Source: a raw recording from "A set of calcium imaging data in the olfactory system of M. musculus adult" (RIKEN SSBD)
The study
The authors use in vivo two-photon GCaMP imaging of sensory neurons, their axon terminals in glomeruli, and mitral/tufted cells, to compare activity during nasal airflow (natural breathing, artificial sniffing or continuous flow) and during odors at several dilutions.

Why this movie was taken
It is one recording of the odor series, in a living tracheotomized mouse. GCaMP3 reports calcium in mitral/tufted cells (dendrites in glomeruli, inferred). Odor: benzaldehyde 1:100 (inferred from the label), for 12 s; onset is not recorded, estimated at about 55 s, so offset would be near 67 s. Artificial sniffing, one cycle per 0.6 s (inferred). Both panels show the same 509 x 24 µm strip (0.66 µm per pixel). Top: gray fluorescence, lightly smoothed. Bottom: dF/F against the 48-53 s mean, 4 µm blur; black no change, red +30%, yellow +80%, white +150% or more, blue -25%, cyan -50%. Frames are 0.106 s apart, each the mean of 3 scans, covering 48.0-75.9 s of an 81 s recording. No motion or bleaching correction.

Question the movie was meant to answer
Does calcium signal along the strip change around the odor period, and if so where, when, and with what relation to the sniff cycle?

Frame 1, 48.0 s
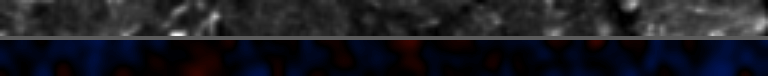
Mitral and tufted cells, the output neurons of the olfactory bulb, probably contribute most of the GCaMP3 signal here, through apical dendrites that branch inside glomeruli. In each glomerulus, the axons of sensory neurons sharing one odorant receptor release glutamate onto these tufts, while periglomerular and short-axon cells add inhibition. Receptors differ in their affinity for benzaldehyde, so neighbouring glomeruli can be excited, suppressed or left unaffected. Airflow also matters: each artificial sniff delivers odorant, and in other work flow itself can drive sensory neurons mechanically, so output cells may follow the 0.6 s cycle even in clean air. The experiment asks how a fairly strong odor changes this ongoing activity.

About 7 s before the estimated onset, the tissue is at its pre-odor baseline. Resting fluorescence shows dim, textured neuropil crossed by brighter short processes, probably labelled dendrites, with dark gaps that may be vessels or unlabelled cell bodies. Calcium lies close to its reference level throughout: only faint, scattered patches sit slightly above or below it, and no glomerulus-sized domain stands out. Such patches could be spontaneous or sniff-driven fluctuations, but photon noise or slight brain movement would look similar, and a single frame cannot reveal sniff locking.

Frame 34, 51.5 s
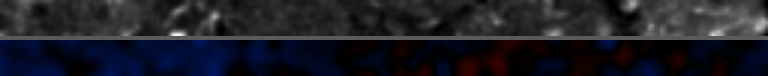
The output-cell network remains at its pre-odor baseline, but it is not silent. Neuropil beyond the branching processes, and the processes themselves, rise and fall by roughly 5-6% every 0.6 s, the inferred sniff period; this rhythm fades to under 1% toward the middle of the strip. In other work, sensory neurons respond mechanically to air pressure [PMC8007577], so airflow probably drives these dendrites weakly in clean air. Sideways movement at this rate is only hundredths of a micrometre, but image contrast changes slightly in step, so a small rhythmic focus change could contribute.

At about 50.1-50.7 s, calcium also rises across the bright neuropil beyond the dark gap, by about 10% on average and more near its outer edge, and is back to baseline by 50.9 s. It lasts about one sniff cycle while the processes keep their positions, which suggests a short burst shared by dendrites of one glomerulus. The dips at the opposite end at 49.7 and 51.5 s are troughs of the 0.6 s rhythm, not inhibition. Any odor response must exceed these excursions or outlast them.

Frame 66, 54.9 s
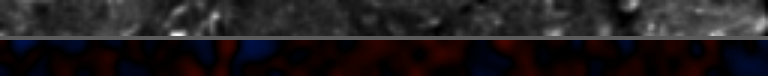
The output cells are still showing only baseline activity, and no odor response has appeared by the estimated onset. Beyond the branching processes, calcium keeps rising and falling every 0.6 s, with crests of roughly 5-13%, so the low values seen there at 54.4 s are troughs of that rhythm and not sustained inhibition. Weak airflow drive remains the likeliest source, with a small rhythmic focus change as the alternative.

The bright neuropil beyond the dark gap, which had the earlier burst, dips slightly at 52.0 s, then rises by about 6% at 53.0-53.5 s and stays patchily raised to about 54.4 s. It follows the sniff rhythm poorly. At 53.5-53.6 s a separate stretch of dim neuropil beside the branching processes rises by about 9%, together with the crest at the neighbouring end, and fades within about 0.2 s. These rises are close to the noise, so they could be spontaneous or airflow-driven input to a few glomeruli. If odor has just entered the nose, receptor transduction and synaptic drive have not yet raised calcium detectably.

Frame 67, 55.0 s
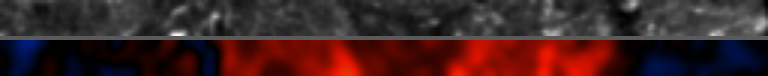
Output cells along the middle of the strip are now excited together, probably the first response to benzaldehyde. Within about 0.1 s, calcium climbs from near reference to roughly 10-25% above it across some 260 µm, wider than any baseline burst. That span would hold several glomeruli, and two stronger zones separated by a weaker stretch suggest at least two inputs of different strength. A fairly strong odor can recruit many receptor types, whose axons release glutamate onto the tufts; depolarization then opens calcium-permeable channels in many dendrites almost at once.

The activated region ends abruptly beside the bright branching processes on one side and near the dark gap on the other, while both ends stay near or slightly below reference. With processes holding position, this patterned rise argues against a focus shift. The weak dips match earlier fluctuations, so inhibition is not established. One frame cannot yet separate an odor response from an unusually large airflow-driven burst; persistence or repetition with each sniff would help.

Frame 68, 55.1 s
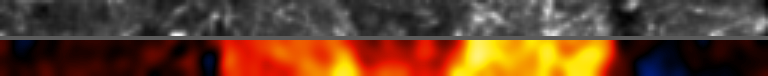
The output cells' excitation is still building. Within another 0.1 s, calcium roughly triples across much of the active stretch, and individual processes now stand out in resting-fluorescence detail. The zone next to the dark gap, about 105 µm wide, leads at roughly 60-90% above reference. The zone beside the branching processes reaches about 30-55%, while the stretch between them lags at 20-40%.

The active borders barely move, so the dendrites are intensifying in place rather than passing a wave to their neighbours. This fits glomeruli driven in parallel by their own sensory axons, with different gains probably set by receptor affinity; the weak stretch could be a less sensitive glomerulus or sparsely labelled tissue between two. GCaMP3 responds slowly, so the climb probably trails the firing and synaptic input behind it.

The size now makes a baseline burst unlikely and an odor response more convincing. Both ends stay within earlier fluctuations, and a fraction of one sniff cannot show sniff locking.

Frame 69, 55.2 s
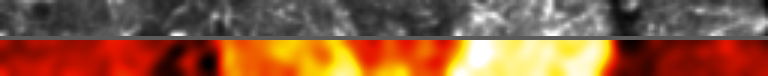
Excitation now reaches output-cell dendrites at both ends of the strip, about 0.2 s after the middle responded. In one frame, calcium there jumps from near reference to roughly 20-30% above it over about 100 µm beyond the branching processes, and somewhat less beyond the dark gap. The leading zone meanwhile climbs to about 120-150% and its neighbour to 50-80%; the stretch between lags at 35-55%.

The end regions rise almost together, while the branching processes between one end and the active zone stay near baseline. That argues against a wave spreading outward or scattered light from the brightest zone. More likely, their glomeruli receive weaker or later sensory drive, as expected from lower-affinity receptors, though lateral excitation within the bulb could contribute. A slight focus change could add to these modest rises, but processes hold position. The earlier weak dips at the ends clearly did not lead into odor inhibition.

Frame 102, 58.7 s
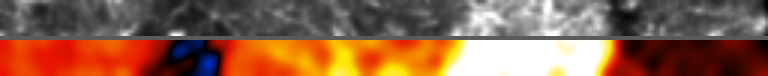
The output cells now pulse with a 0.6 s rhythm on top of their odor excitation, as expected if each artificial sniff delivers a fresh dose of benzaldehyde. Calcium in the neighbouring zone and at both ends rises and falls by about 20-25% in nearly every cycle. The leading and neighbouring zones crest about 0.1 s before the two ends, perhaps because weaker glomeruli are driven later in each sniff.

Under these pulses the glomeruli diverge. The leading zone stays near or above 150%, where the display saturates; its resting-fluorescence panel suggests a plateau near 160-190%. Its neighbour, averaged over each sniff, eases from about 70% to 55%, and the end beyond the branching processes from about 65% to 48%. Beyond the dark gap, dendrites peak at 60% at 55.9 s, then settle to a mean near 20%, with pulses between about 8% and 30%; they stay weakly driven.

Such unequal decay argues against a uniform fall in odor delivery and could reflect receptor adaptation or inhibition by recruited interneurons. Two small spots among the branching processes fall about 10% below reference and stay low. Local inhibition is possible, but the processes also fade and change in appearance, so a small focus or vessel change could contribute.

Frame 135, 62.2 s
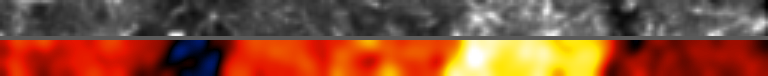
The most strongly driven output cells are now slowly losing excitation while odor is presumably still present, and each sniff still adds a pulse. The leading zone, averaged over each cycle, sinks from above the display's ceiling to about 120%, with pulses between roughly 100% and 135% by 61.6-62.2 s. Its part toward the dark gap fades first, while a patch at the opposite edge stays highest, so its dendrites do not decay uniformly. The neighbour eases to about 49%, and the end beyond the branching processes falls from about 48% to 36%.

This decline over seconds is much slower than the sniff rhythm. It fits receptor adaptation, reduced transmitter release or growing local inhibition, which calcium cannot distinguish; in other work, habituation after a 30 s odor was mainly peripheral [PMC4585128].

Beyond the dark gap, the opposite happens: the mean climbs from about 20% to 27%, and the pulses grow to 35-40%. Opposite trends on either side argue against bleaching alone. Relief from lateral inhibition is possible but not shown. The two below-reference spots become shallower, from about -9% to -5%, so whatever causes them is easing.

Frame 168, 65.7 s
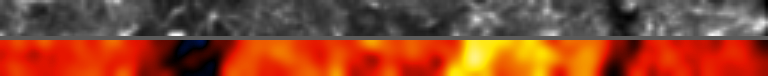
Output cells beyond the dark gap answer each sniff more strongly while the strongest responders keep fading, so benzaldehyde input is not driving all glomeruli in step. Beyond the gap, the mean rises from about 25-30% to 32-37% and the pulses reach 45-48%, falling to about 20-25% between sniffs; these single-cycle swings are regular 0.6 s pulses. The slow increase over several sniffs is therefore a gradual change in gain, not a renewed burst.

The leading zone meanwhile falls from a mean of about 120% to 65%, lowest toward the gap, but its pulses remain deep, roughly 50-83% by 65.5 s. Its neighbour weakens for one sniff near 63.6 s, then pulses between about 35% and 60% again; the far end holds near 35-39%. Continuing adaptation or inhibition could explain the decline, and clear pulses show that odor drive or airflow is still reaching these cells. Weaker output from the leading zone might relieve lateral inhibition across the gap, though slow changes in the sensory input itself are equally possible. The below-reference spots keep shrinking, to about -3%, leaving their cause open.

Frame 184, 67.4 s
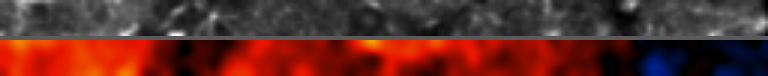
The output cells stop receiving odor-driven pulses at about the estimated odor offset. Crests at 66.1 and 66.7 s are the nineteenth and twentieth sniff pulses since 55.0 s; the next, due to start rising at about 67.0 s, fails to appear in the leading zone, its neighbour or the dendrites beyond the gap. Twenty cycles make 12 s, which supports the estimated odor duration and strengthens the case that sniffs drove the response.

Without that pulse, the leading zone drains from about 75% to 17% by 67.4 s, its neighbour from 54% to 21%, and dendrites beyond the gap from 47% to just below reference. The fall follows a time constant near 0.45 s, so loss of drive plus clearance of calcium and GCaMP3 signal could account for it; added inhibition is not required. The dip below reference is no deeper than baseline excursions.

The end beyond the branching processes behaves differently: it pulses once more, to about 44% at 67.3 s. The rise is about the size of its clean-air rhythm, so airflow on top of slowly falling odor excitation probably explains it. This local difference argues against a global focus shift.

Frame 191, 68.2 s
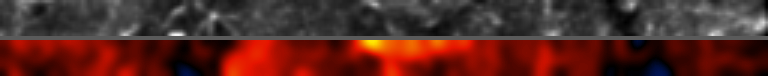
Excitation now drains from the output cells at the far end, beyond the branching processes, shortly after the probable odor offset. Their calcium falls from about 36% to 13-15% in 0.8 s, with a small shoulder at 67.8 s where the next pulse of their rhythm would fall. Their shutdown is therefore mostly delayed; later loss of sensory drive, or slower clearance of dendritic calcium and GCaMP3 signal, could explain it.

Shutdown is uneven. A small group of dendrites in the stretch between the leading zone and its neighbour stays excited, climbing from about 50% to over 60% and locally to 80%, while the neighbour holds near 25%. Residual odorant or recurrent excitation may sustain them. The leading zone itself reaches its lowest level, about 7%, at 67.8 s, then rises slightly to about 15% at 68.1 s, too little yet to call a renewed response.

Beyond the gap, dendrites sit up to 5% below reference, then about 7% above it at 68.2 s, except for one spot that stays low. These values lie within baseline excursions, so post-odor inhibition is not established.

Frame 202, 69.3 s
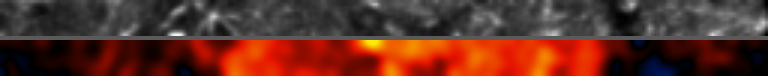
The output cells of the leading zone become excited again about 2 s after the estimated odor offset, in a series of growing pulses. Crests near 68.1, 68.8 and 69.3-69.4 s reach about 15%, 24% and 38%, with partial sags between, so the spacing is again 0.6 s. But these crests fall about a quarter of a second, nearly half a cycle, away from where the odor-driven pulses would have continued, while the branching processes keep their earlier rhythm. The drive has therefore changed its timing. Weaker input from residual odorant could act later in the cycle, odorant could return on the opposite phase of airflow, or the cells could fire in gaps left by rhythmic inhibition; the movie does not separate these.

The neighbour holds 24-30% without clear pulses, and the small dendritic group in the stretch between them stays near 65%. The far end falls toward reference, with small crests at 68.6 and 69.1 s, when the leading zone is low; it keeps the original phase, so the alternation is a difference in sniff phase. Beyond the gap, calcium is near reference apart from one spot 6-8% below it, possibly from local inhibition.

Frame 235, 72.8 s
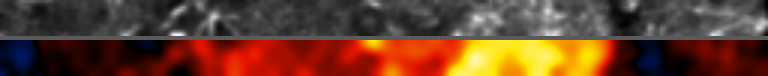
The output cells of the leading zone mount a second, sustained excitation well after the estimated odor offset. Averaged over each sniff, their calcium climbs from about 40% at 69.5-70 s to 65% by 71 s and about 78% by 72 s, within the same borders as the first response. The build-up is a staircase: each 0.6 s cycle adds a pulse of roughly 20%, with crests of about 57%, 71%, 76%, 85% and 89%, keeping the shifted timing seen at 69.3 s. Those first pulses were therefore the start of this rebound. Resting-fluorescence processes brighten in place, arguing against a focus shift.

The neighbouring zone stays between about 20% and 30% and does not pulse clearly, so lingering odorant would have to favour one set of receptors. In other work, reverse nasal airflow delivers odorant effectively to only a subset of glomeruli [PMC3626767], one possible route here. Recurrent excitation within this glomerulus or release from inhibition is also possible.

The far end is back near reference by 70.7 s, with only its small clean-air rhythm. Beyond the gap, calcium wanders between about -8% and +9%, as it did before odor, so the dip at 72.2 s does not show lateral inhibition.

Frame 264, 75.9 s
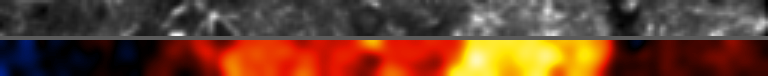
The output cells of the leading zone stay excited to the end of the movie, about 9 s after the estimated odor offset, and their neighbour briefly joins the rebound. The leading zone holds a mean near 80% within fixed borders and still pulses every 0.6 s between about 72% and 93%, at the shifted phase. The neighbour climbs from about 24% to 35% at 73.1 s and 41-45% by 73.9 s, most strongly beside the branching processes, then eases to about 36%. This delayed recruitment weakens my earlier argument that lingering odorant would have to favour one set of receptors. Odorant re-entry on each cycle, excitation within or between glomeruli, or waning inhibition could each sustain both.

The small dendritic group between the zones eases slowly to about 50%. At the far end, calcium keeps only its clean-air rhythm of a few percent around reference. Beyond the gap it stays between about -5% and +10%, within baseline excursions, so neither end shows lasting inhibition. The branching processes, by contrast, now sit about 13-16% above reference, a slow rise since offset that could be dendritic calcium or a small drift in focus.

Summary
Mitral and tufted cells probably supply most of the GCaMP3 signal, through dendrites excited by sensory axons and shaped by local interneurons within glomeruli. From 48.0 to 54.9 s they show small calcium fluctuations, including a 0.6 s rhythm of about 5-6% at the end beyond the branching processes. At 55.0 s excitation begins together across about 260 µm, and by 55.2 s it reaches both ends. One zone about 105 µm wide, beside the dark gap, leads and exceeds 150%; neighbouring dendrites respond less. Nearly every 0.6 s cycle then adds a pulse. Beneath the pulses, dendrites beyond the gap fall to a mean near 20% by 58-59 s and recover to about 34%, while the leading zone declines slowly, consistent with adaptation or growing inhibition. After the twentieth pulse at 66.7 s the next is missing, and calcium drains by 67.4 s; the far end follows by 68.2 s. From about 68.8 s the leading zone rebounds in growing pulses within the same borders, reaching a mean near 80% from 72 s to the end. Its neighbour rises again at 73-74 s. The circuit therefore has not returned to baseline when the movie ends.

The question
Largely answered. Calcium clearly changes around the odor period: 55.0-55.2 s shows a rapid rise, 58.7-65.7 s unequal decay, 66.7-67.4 s a steep fall, and 68.8-75.9 s a rebound. The change is strongest in the leading zone and weaker toward both ends. The response pulses at 0.60 s, the inferred sniff period, and twenty pulses fill the estimated 12 s. During odor, the leading zone and its neighbour crest about 0.1 s before both ends. Three other trials of this odor on the same strip repeat the sequence, and all four responses start at the same phase of the clean-air rhythm although their onset times differ by up to 0.4 s. Sideways tissue movement runs mainly at about 0.42 s, perhaps the animal's own breathing, so it does not explain the 0.60 s pulses. There is still no airflow or odor trace and no clean-air trial, so true inhalation phase is unknown, and the weak clean-air rhythm could include a small focus change. Sustained inhibition is unproven.

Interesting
1. The leading zone's rebound, from about 68.8 s to the end at 75.9 s, pulses about 0.26 s later in the cycle than its odor response, nearly half a cycle, while the branching processes keep their phase. Rebound and shift recur in all four trials. I am confident of both, not of the cause: weaker residual odorant, odorant returning on the opposite airflow phase, or rhythmic inhibition. Recording airflow and odor, flushing the nose, imaging sensory terminals and blocking local receptors would separate these.

2. At 68.2 s the strongest activity lies mainly in the stretch that lagged at 55.0-55.1 s, between the two main zones. A small group there holds about 50-65% through and after the odor, and this recurs in other trials. It may be a separate glomerulus or cell group with slow kinetics. I am moderately confident; glomerular outlines and several odor dilutions would test it.

3. Dendrites beyond the gap weaken early, then answer sniffs more strongly from about 60 to 66.7 s while the leading zone fades. Changing inhibition or sensory input could explain this. The time course is fairly secure, but its cause is not. Imaging interneurons and blocking GABA receptors would help. The branching processes change appearance during odor and sit above reference after it, in all four trials, so odor-linked focus or vessel changes should be checked there.

